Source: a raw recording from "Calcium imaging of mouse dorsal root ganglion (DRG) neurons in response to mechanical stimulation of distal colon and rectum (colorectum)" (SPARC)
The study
The authors image dorsal root ganglia (T12 to S1) still connected to the colorectum ex vivo, in 32–34°C Krebs solution. They apply distension, mucosal shear and then chemicals (acidic hypertonic solution, inflammatory soup) to the colorectum, to characterise the chemosensitivity of its sensory neurons and map where they lie.

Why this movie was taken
It is one of many recordings collected to find neurons responding to each stimulus, not chosen for what it shows. It films the L6 ganglion of a female mouse, 25.1 weeks, saline group. VGLUT2 neurons express GCaMP6f (brighter when calcium rises); only a small share of them serve the colon. The stimulus, read from the file name, is probably graded distension (steps from 15 to 60 mmHg); onset times are not recorded. Top: widefield fluorescence, reduced in size. Bottom: same field, aligned, each spot's rise over baseline relative to its surroundings (black none, white 4%), lightly smoothed in space and time. It hides field-wide changes; focus shifts, movement or debris can light it up, and rings or crescents are probably dust. 175 frames, one in 12 of 2100, so brief events can be missed; no time stamps (complete recordings last about 30–35 s). Scale unknown.

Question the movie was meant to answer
Do any neurons in this ganglion change their calcium signal during the recording, and if so, where and when?

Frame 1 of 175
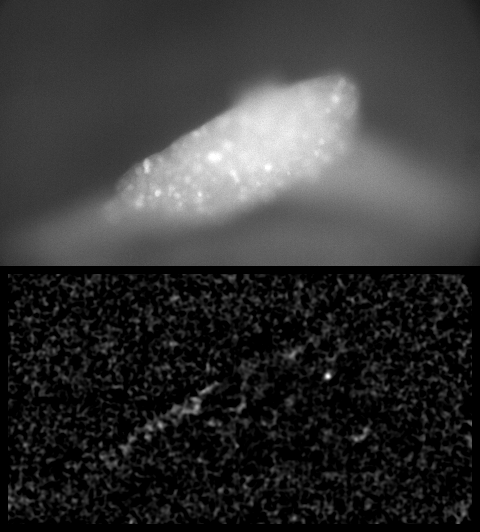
This L6 dorsal root ganglion houses the cell bodies of sensory neurons, each sending one axon branch to the periphery and one to the spinal cord. A minority innervate the colorectum, which is still attached. When the bowel wall stretches, mechanosensitive endings depolarise and fire; spikes that reach the soma open voltage-gated calcium channels, and GCaMP6f brightens, usually rising fast and decaying over about a second or more. Graded distension, the probable stimulus, should therefore pick out a few stretch-sensitive cells, with low-threshold afferents joining before high-threshold ones.

The ganglion now looks mostly quiet. Its many bright somata, scattered toward the tapered end and along the margins, show resting fluorescence, which reflects expression, resting calcium and depth as much as activity; the hazy centre probably sums out-of-focus cells. One compact, soma-like spot near the blunt end already stands above its own baseline, coinciding with a small cell there. That neuron may be spontaneously active or recovering from earlier firing, but one frame cannot show its time course or link it to the colon. The weak band along the ganglion's long edge follows tissue contour rather than cells, so slight movement or focus shift explains it better than calcium.

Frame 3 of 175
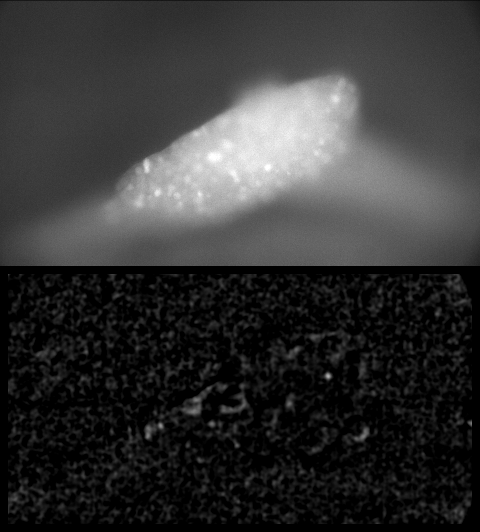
The small neuron near the blunt end is probably clearing calcium after firing that began before or at the start of the recording. Its signal is still strong in the next sampled frame, then clearly weaker by this one, while staying compact and fixed in place. Given the likely recording length, this takes roughly 0.4 s, a plausible pace for GCaMP6f decay as pumps and exchangers remove calcium and the indicator releases it. The fall favours recovery from earlier activity over a steadily raised level, but the unseen onset leaves spontaneous firing and a stimulus response equally open.

No other soma convincingly switches on. Along the ganglion's long edge the band shrinks toward the tapered end and breaks into patches and curved outlines that follow tissue and cell borders, which strengthens the case for slight tissue movement or settling focus rather than neurons firing together. So there is no sign yet of a group of stretch-sensitive afferents being recruited.

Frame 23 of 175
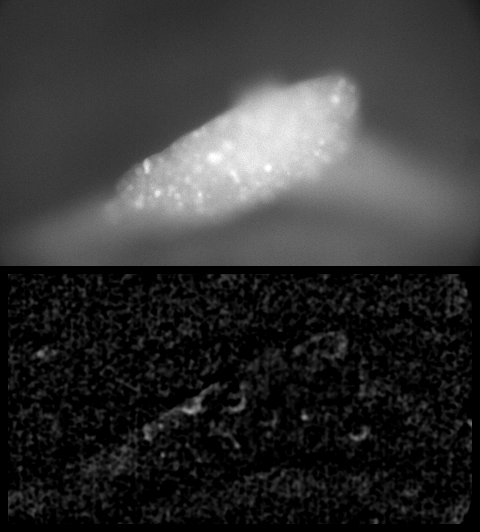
The small neuron near the blunt end has returned to its baseline. Its signal was lost in the background about 1.4 s into the recording and stays undetectable for the following 3 s. That fits one calcium load that was pumped away; in this preparation somatic GCaMP6f usually recovers within 1 to 2 s [PMC6513768].

A different cell is probably taking in calcium slowly. A compact, soma-sized spot nearer the middle of the ganglion, beside the small somata of its blunt half, emerged about 2 s ago and has kept strengthening, gaining roughly 2% in the raw fluorescence. A small soma near the tapered tip has also begun to brighten over the last second. Low-rate firing, with each spike adding calcium before the last load is cleared, could explain both, but they are weak and need a decay to complete a transient.

The tissue holds its position throughout, so displacement cannot produce these rises; the edge band and crescents keep a nearly constant pattern and show no soma-like onset. No group of afferents is recruited together, and nothing here marks a distension step.

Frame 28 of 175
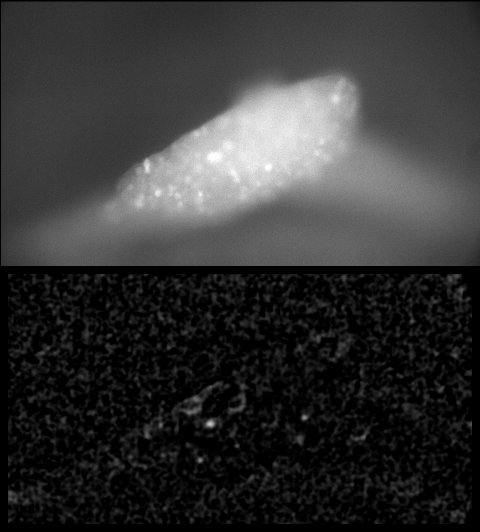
The ganglion has just been displaced, probably by the first distension step, and a neuron in the tapered half brightens with it. The tissue jumps within one sampled frame, and sibling recordings of this ganglion jump at nearly the same moment, as expected if bowel stretch pulls on the attached nerve each time. No pressure trace confirms it.

A compact signal centred on the brightest soma of the tapered half strengthens over roughly 0.4 s to become the strongest in the ganglion. A short burst of spikes opening voltage-gated calcium channels would do this, and an onset with the step would suit a stretch-sensitive afferent. However, so bright a cell is the one most easily lit by displacement, so its onset alone cannot separate the two. The signal fills the soma rather than one edge and other bright somata do not follow, which favours calcium.

A smaller soma near the lower margin of the blunt half brightens over the same frames and is a second candidate. The cell near the middle was already raised before the jump and holds its level, so the step did not start its rise. The edge band fades as the field shifts.

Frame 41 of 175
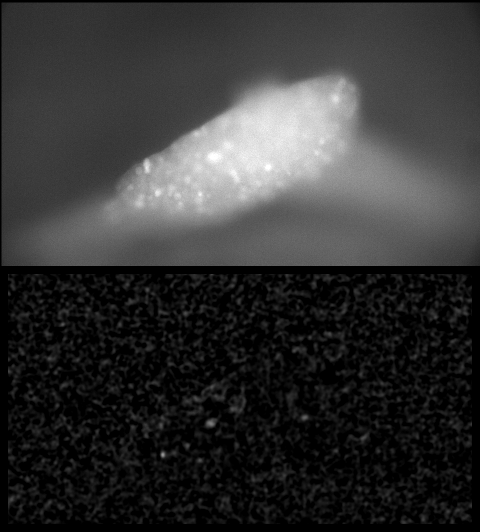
The bright neuron in the tapered half is probably starting to clear calcium although the presumed distension is still on. Its signal stayed high for roughly 1.5 s after the last note, with one dip, then fell to a little over half its peak while staying centred on the soma. The ganglion has not moved back but creeps further in the same direction, so the fall is not the displacement reversing. A short train of spikes that stops during maintained stretch would look like this, as in a rapidly adapting afferent.

The soma near the lower margin of the blunt half completes a clearer transient: it rose with the jump, peaked about 1.4 s later and dropped to background over the next 1.5 s, again while the tissue stayed displaced. It is therefore a plausible stretch response that adapts, though one rise cannot show dependence on pressure.

The small soma near the tapered tip has been raised, with fluctuations, throughout this interval and strengthens in the latest frames. It was brightening before the jump, so the step did not recruit it. The cell near the middle declines only slowly. One or two cells changing near the step and others ignoring it is sparse, mixed activity rather than a recruited group.

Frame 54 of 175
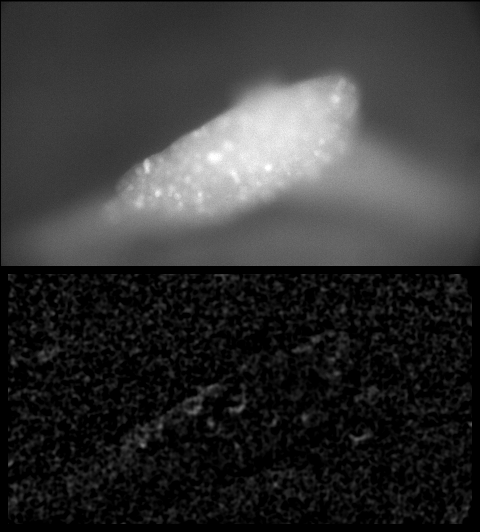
The ganglion has just shifted most of the way back, probably as the first distension step is released about 5 s after it began. Sibling recordings shift back at a similar time, and this group has described 5 s pressure steps for the same preparation [PMC6513768]. The edge band and crescents strengthen with the return, as displaced optics dust and tissue borders should.

The bright neuron in the tapered half goes on clearing calcium. Its signal lingered for about 1.5 s after the last note's partial fall, then sank to less than half its peak. Further spikes or slow clearance after a train could explain the plateau.

The small soma near the tapered tip faded within about a second, and the cell near the middle continues its slow decline. Another small soma, in the lower half midway along the ganglion, appeared, peaked and faded over roughly 2 to 3 s while the tissue was held displaced, probably a transient of its own that began well after the step.

The small neuron near the blunt end starts to brighten in the last two frames, after the return rather than during the stretch. Cells active one after another, without a shared onset, fit independent firing better than recruitment by one step.

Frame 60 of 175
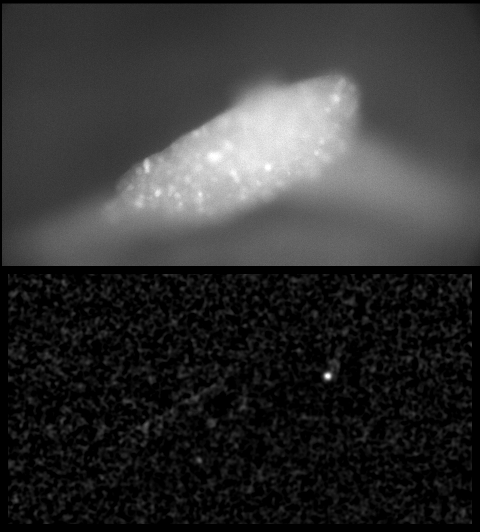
A small neuron near the blunt end is firing, giving the clearest calcium rise so far, and it began while the bowel was probably not distended. Its signal climbed over about half a second to the top of the display range, all after the ganglion had shifted back and before it shifts out again in the latest frame. It gains about 5% in the raw fluorescence, where a bright point now stands out. Spikes, probably a burst, would open voltage-gated calcium channels faster than pumps can clear the calcium. It occupies the same place as the soma active at the start, so this is very probably that neuron firing again.

The tissue holds still during the climb, so displacement cannot produce it. Firing that starts in the gap points to spontaneous discharge, although an afferent excited by release of stretch would also start here.

The latest frame brings a second abrupt displacement, probably the next distension step, and the edge band and crescents fade with it while this soma stays bright. The bright neuron in the tapered half keeps only a modest residue, and a soma near the lower tapered margin flickers weakly.

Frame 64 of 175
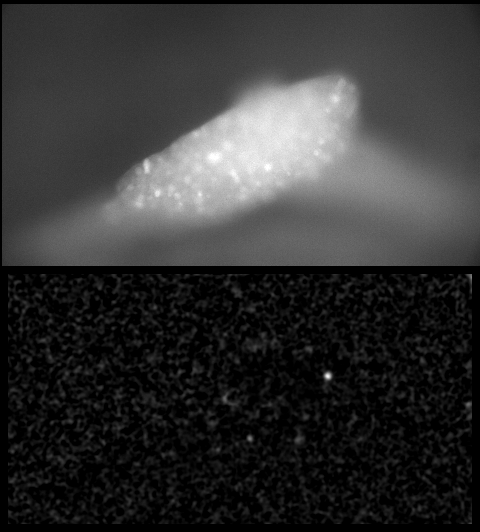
The small neuron near the blunt end keeps its calcium high through the start of what is probably the second distension step. Its signal is the strongest in the ganglion for about 0.7 s more, and neither the display nor the raw fluorescence falls enough to show clearance. So long a hold suggests a train of spikes rather than one, although slow clearance from a large load would look similar. Since the rise preceded the step, the step did not start it, and no further rise is visible with the jump.

Two other somata brighten shortly after the displacement. The one in the lower half, midway along the ganglion, was faint one sampled frame ago and is now compact and clear; it lies where the earlier transient occurred, so it is probably the same cell firing again. The soma near the lower margin of the blunt half, which also rose with the first step, is rising too, more weakly and more diffusely. A repeat at the second step makes it the better candidate for a stretch-sensitive afferent.

The bright neuron in the tapered half does not respond again and declines further. The edge band fades while a crescent appears elsewhere, as displacement should produce.

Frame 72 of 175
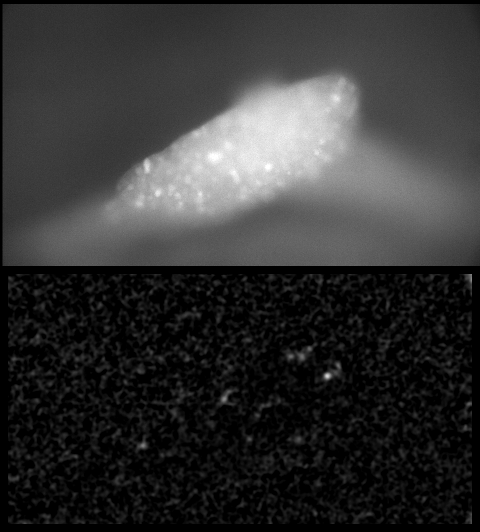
The small neuron near the blunt end is still loaded with calcium, and its firing probably wavers rather than stops. Its signal stayed near the display limit for about another second, then dipped by about a quarter over the last half second, while most of its gain remains in the raw fluorescence. Slower firing would let extrusion gain briefly on calcium entry, but a dip this small does not establish clearance.

The small soma in the lower half, midway along the ganglion, stayed strong for about a second before weakening, which supports a second burst there. The soma near the lower margin of the blunt half peaked in the first second after the probable second step and then partly declined while the tissue stayed displaced, as it did at the first step. An afferent that adapts to maintained stretch would behave this way, though the signal is small.

A compact spot has emerged near the tapered tip, beside a bright elongated soma, and other patches brighten near the active neuron. The ganglion is held displaced with little further movement in this interval, so displacement alone explains the tip cell less well than a slow calcium rise. These rises are spread over a second or more and do not start together.

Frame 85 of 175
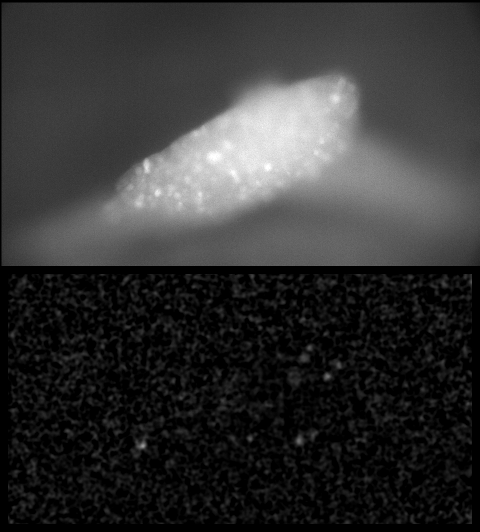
The small neuron near the blunt end probably fires in bursts and is now partly clearing calcium. Its signal dipped, recovered to full strength, then fell to about half over the last 0.8 s; the raw fluorescence loses roughly a third of its gain, so a substantial load remains. A second burst could have refilled it before pumps gained again. The fall starts about 0.6 s before the ganglion shifts back in the latest frame, so neither the shift nor release of stretch began it. A neighbouring spot brightened meanwhile, which may colour part of the dip.

That return shift comes about 5 s after the last outward jump, as at the first step, and probably marks release of the second distension.

The spot beside the elongated soma near the tapered tip weakened, then returned and has strengthened for over a second while the tissue was held displaced, so a slow calcium rise has become more likely than movement. The soma near the lower margin of the blunt half wavers but stays raised until the displacement ends, which keeps it a candidate for stretch sensitivity. A small soma in the lower tapered half flickered for about a second. Rises and falls otherwise remain out of step.

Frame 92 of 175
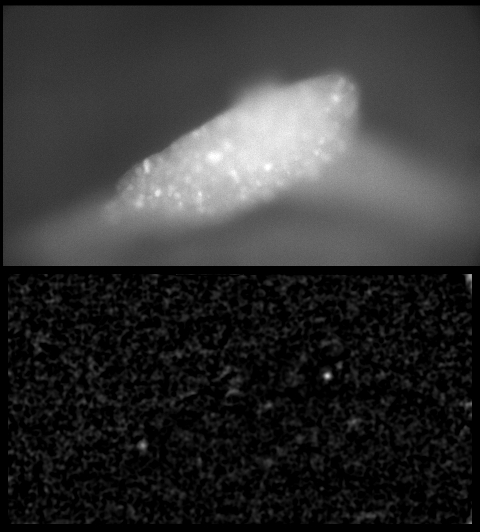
The small neuron near the blunt end is firing again, before its last calcium load had cleared and while the bowel is probably not distended. From about half strength its compact signal climbs over roughly 0.7 s to become the strongest in the ganglion, holds for about 0.4 s, then dims only slightly. The whole climb falls between the ganglion's return and its next outward jump, which comes in the latest frame. A fresh burst of spikes reopening calcium channels fits best. Two climbs begun in gaps, with none at a jump, favour irregular spontaneous firing over a response that tracks stretch.

The soma near the lower margin of the blunt half does the opposite: it fades within about 0.6 s of the return and begins to rise again with the latest jump. That timing follows the probable distension steps, though displacement at the jump itself can add to the rise.

The cell near the tapered tip stays strong through both shifts, weakening slightly only in the last frame. It persists although the tissue has moved back and out again, which supports a small, prolonged calcium rise that is not an effect of position. The new crescents near the middle accompany the jump and are not cells. No group of neurons joins in.

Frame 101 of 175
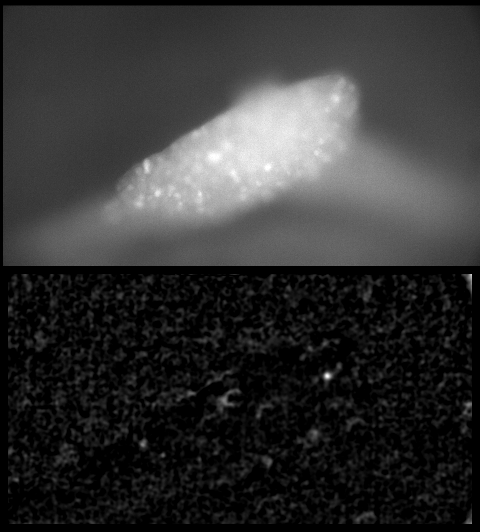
The small neuron near the blunt end keeps firing through what is probably the third distension step. Its compact signal stays the strongest in the ganglion for roughly another 1.7 s, so the slight dimming before was not the start of clearance. Further spikes keeping calcium entry in balance with extrusion fit best, although the display limit could hide a slow change. Because the climb began before the step, maintained stretch did not start this discharge.

The soma near the lower margin of the blunt half responds briefly again. It peaks within half a second to a second of the jump and fades over the next second while the ganglion stays displaced, so displacement cannot account for the fall. A rise at each of three successive steps is the best evidence so far for an afferent that senses stretch and adapts, although the change is only about 1 to 2%.

The cell near the tapered tip weakens over the last second and may be starting to clear its small load. A broader patch nearby in the blunt half brightens and holds with the displacement, as do the central crescents, so movement explains it better than a deeper soma. The other bright somata stay silent.

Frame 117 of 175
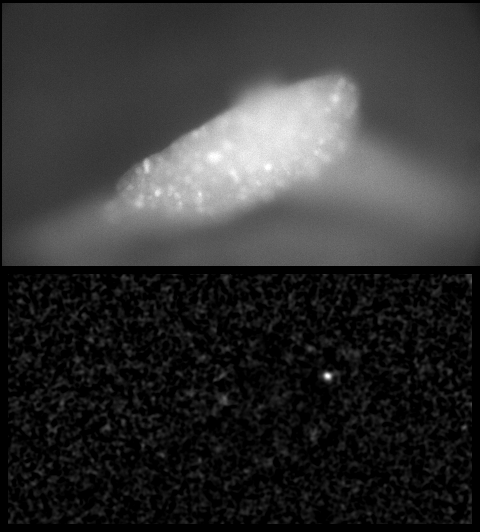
The small neuron near the blunt end is probably still firing. Its compact signal stays near the display limit for roughly another 3 s, so calcium has been high for about 5 s since the last climb. Slow clearance alone is unlikely over such a hold, since somatic GCaMP6f in this preparation usually recovers within 1 to 2 s [PMC6513768]; continuing spikes that keep entry in balance with extrusion fit better.

The ganglion shifts back in the latest frame, again about 5 s after the outward jump, so this is probably the release of the third distension step. The edge band and central crescents nearly vanish while this neuron stays just as strong, which confirms that its signal does not depend on position.

The cell near the tapered tip declines slowly, with small fluctuations, to about half while the tissue is still held displaced. That decline before the return supports the small, prolonged calcium rise suspected there, now being cleared. The broad patch in the blunt half dims as the field moves back, which favours movement over a deeper soma. The soma near the lower margin stays near background for most of the interval. One neuron is convincingly and continuously active, and no others join it.

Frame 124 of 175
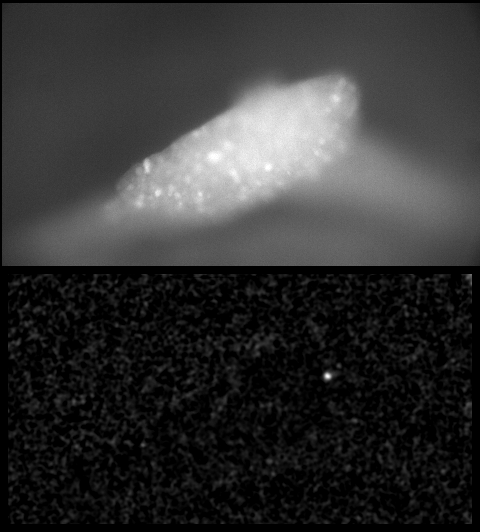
The small neuron near the blunt end keeps firing after the probable third distension has been released, which argues against maintained stretch as its drive. The ganglion stays in its returned position throughout this interval, yet the compact signal remains far above every other cell for roughly another 1.3 s, so its calcium has now been high for over 6 s. A slowly adapting afferent should slow when its ending relaxes; pumps would then lower the calcium within a second or two. Instead the signal is at most slightly weaker midway and recovers. Ongoing spontaneous discharge is now the better explanation, though sustained after-discharge following a stretch cannot be excluded.

Two small spots in the tapered half flicker weakly and fade within a few sampled frames, and a faint patch near the middle wavers and is lost by the end. None builds up as a calcium transient should. The cell near the tapered tip keeps a low, steady residue of its earlier rise. A faint shoulder appears beside the active neuron in the last frames, along with diffuse patches over the hazy centre, too weak to count as a recruited neighbour.

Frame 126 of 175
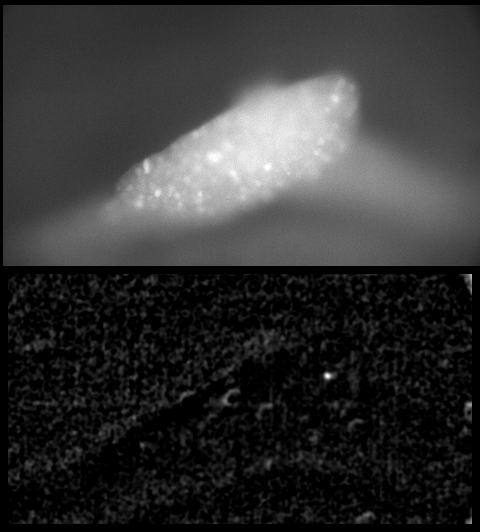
The ganglion has been pulled out abruptly a fourth time, probably by the next distension step, while the small neuron near the blunt end goes on firing. The jump is complete within one sampled frame and comes about 1.6 s after the last return, the same gap as before, and sibling recordings of this ganglion jump at nearly the same time. Irregular bath flow or stage drift would not repeat so closely, so the movement is a reasonable, though indirect, mark of stimulus onset. Along the inside of the ganglion's long edge signal drops while it rises faintly just outside, and crescents appear near the middle, as a shifted border and optics dust should produce. Calcium entry would instead fill individual somata.

The active neuron stays compact and strong through the jump, neither rising nor clearly falling, so the new step adds nothing visible to its discharge. Its faint shoulder persists without growing into a separate soma. One weak spot in the tapered half does not build up, and no other cell shows a convincing onset in these first frames after the jump.

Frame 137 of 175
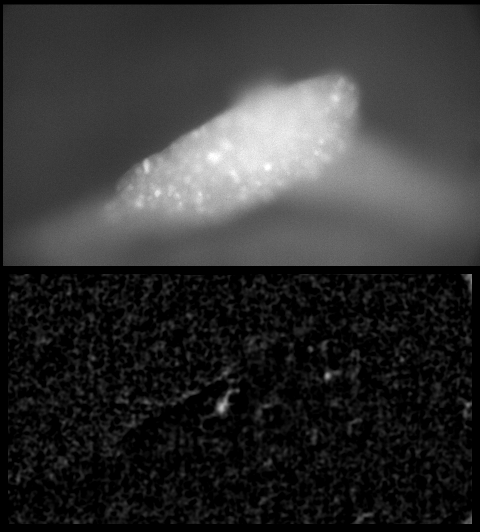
A second soma, near the middle and beside the bright neuron of the tapered half, has probably begun a calcium rise during the fourth distension step. About 0.4 s after the jump, part of the crescent there fills into a compact, soma-sized body, which gains roughly 2 to 3% in the raw fluorescence and then holds for over 1.5 s. The ganglion was displaced almost equally at the third step without this body appearing, so displacement alone does not explain it; a change of focus still could. A spike train that starts only at the last and presumably highest pressure is what a high-threshold afferent would show, but one response in one recording leaves this a guess.

The small neuron near the blunt end is probably clearing calcium at last, after more than 6 s of high signal. It weakens over the first second, falls to less than half, then partly returns by the latest frame. Slowing spikes would let pumps overtake calcium entry, and a few more could explain the partial return. It slows while the tissue is most likely stretched, which again sets it apart from a stretch-driven cell. One neuron falls as another rises, so recruitment remains sparse.

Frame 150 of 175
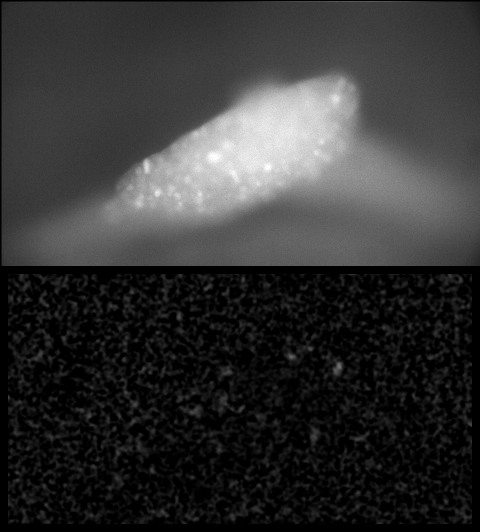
The second soma near the middle probably clears its calcium before the fourth distension is released. Its compact body holds a little longer, then weakens by about half over the next second while the ganglion stays displaced, returns slightly, and is lost when the field shifts back in the latest frame. A fall that comes before the shift is what pumps clearing a calcium load would produce and what displacement would not; only the curved remnant that goes with the edge band belongs to movement. Firing that adapts during the stretch would explain it.

The small neuron near the blunt end has probably finished its long discharge: its signal dims and is lost within roughly 1.8 s, so the partial return in my last note did not become renewed firing. This too happens before the release.

As it dims, a spot appears just beside it, at a brighter soma nearer the blunt end. It builds up in well under a second, while the tissue is still, and outlasts the return shift. A neighbour taking in calcium is therefore more likely than displacement, though it began late in the step and did not stop at the release, so it does not follow the stretch. No group of cells joins in.

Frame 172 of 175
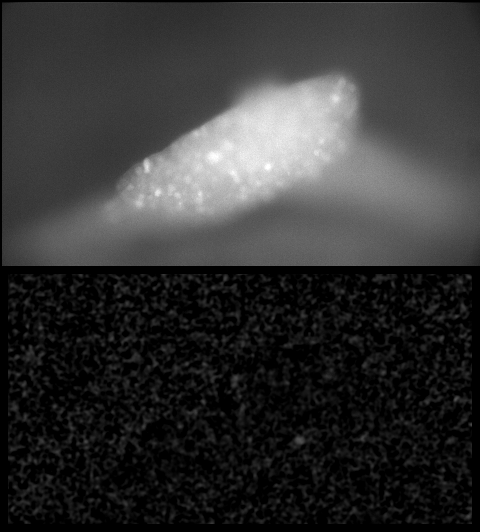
The ganglion has returned to near quiet after what was probably the last distension step. The small neuron near the blunt end does not resume its long discharge, so pumps and exchangers have largely restored its resting calcium; one weak rise lasting about a second, a third of its former strength, could be a few further spikes.

The spot beside it, at the brighter soma, stays raised for about 2.5 s with small fluctuations, then fades over the next second or so and is lost. The ganglion holds its position through that fade, so clearance of a small calcium load now explains it better than displacement, although a slight focus change could still contribute to so bright a cell.

A patch near the tapered tip is too brief to count. The soma near the lower margin of the blunt half, which rose with the first three steps, brightens again in the last few frames although the tissue has not moved. If this is calcium, the cell can also fire without a step, which weakens its claim to be purely stretch-driven. A few weak crescents near bright somata remain dust or border effects. Activity continues singly, with no shared onset.

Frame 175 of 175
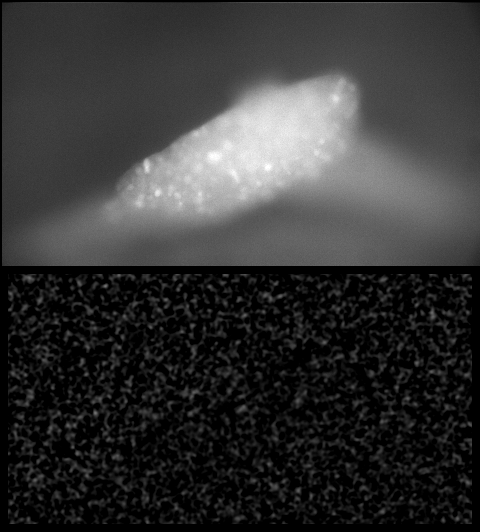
The ganglion ends the recording quiet, with no neuron showing a strong calcium rise. The soma near the lower margin of the blunt half fades toward background, so its last rise lasted about a second, short enough for a few spikes. It came without any displacement of the tissue. The last frame is grainier, so a weak residue could be hidden.

Across the recording, the small neuron near the blunt end is the one clearly active cell, and its rises fit poorly with the probable distension steps: it was loaded before the first, climbed in the gaps, kept firing through one release and fell silent during the fourth. Spontaneous discharge explains it best. The lower-margin soma is a weaker but better-timed candidate for a stretch-sensitive afferent, brightening with the first three steps. The soma near the middle rose only in the fourth, as a high-threshold afferent might, and the bright neuron in the tapered half only around the first. The steps are inferred from how the ganglion was pulled, without a pressure trace, so these links to the colon remain likely or possible rather than shown.

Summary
Each soma in this L6 ganglion belongs to a sensory axon. When its ending fires, invading spikes admit calcium and brighten GCaMP6f; pumps and exchangers then restore rest. The ganglion is pulled out and back four times, each for about 5 s with gaps of about 1.5 s (frames 27–51, 60–84, 92–116, 125–149, assuming a 35 s recording). Sibling recordings of this ganglion repeat the pattern at nearly the same times, and this group has used four 5 s steps of 15 to 60 mmHg [PMC6513768], so these are probably the distensions. A small neuron near the blunt end began with raised calcium and cleared it in about 1.5 s. It climbed at about 11 s, just after the first release, dipped at about 16 s, climbed again in the next gap, stayed high for over 6 s and was lost during the fourth step. The early and late signals share one place, so this is very probably one neuron. Smaller, soma-sized changes occur elsewhere. The crescents are probably fixed dust seen against aligned tissue.

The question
Yes, where and when can be answered; why only partly. The blunt-end neuron changes clearly: high at frame 1, gone by 8, rising at 53–58, down to roughly half on the display at 84–85, high from 88 to about 130, lost by 146. It gains about 5% in raw fluorescence and ignores the shifts. A soma near the lower margin of the blunt half probably brightens by 1–2% with the first three steps (26–36, 62–86, 92–98), and again without one at 170–174. A soma near the middle probably rises by 2–3% only in the fourth step (127–143). The bright neuron in the tapered half probably has a slow transient from the first step (25–29 onset). Slow rises near the middle of the blunt half (from 13) and near the tapered tip (68–130) do not follow the steps. These smaller rises persist when frames with nearly equal displacement are compared, so movement alone does not make them; focus could contribute. No large group responds together. Sampling one frame in 12 could miss others.

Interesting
1. The movie carries its own probable stimulus clock: the nerve seems to tug the ganglion at each distension. The four steps and their repeat in sibling recordings are firm, and a shear recording from another animal lacks them; that pressure causes them, and which pressure is which, is inferred. Test: record with a pressure trace, and repeat after cutting or slackening the nerve.

2. The most active neuron does not follow that clock. It fires before the first step, starts in gaps, outlasts a release and stops during the fourth step, so spontaneous discharge is likelier than slowly adapting stretch sensing; firing triggered by release is not excluded. Test: record without distension, then block spikes with lidocaine on the nerve, which would silence activity arising in the periphery.

3. The better-timed candidates are far weaker. The lower-margin soma could be a low-threshold afferent that adapts, and the middle soma a high-threshold one, but each was seen once and near displacement. Confidence is low. Test: repeat the steps in this focal plane, add shear, and check that each soma responds at the same pressures.

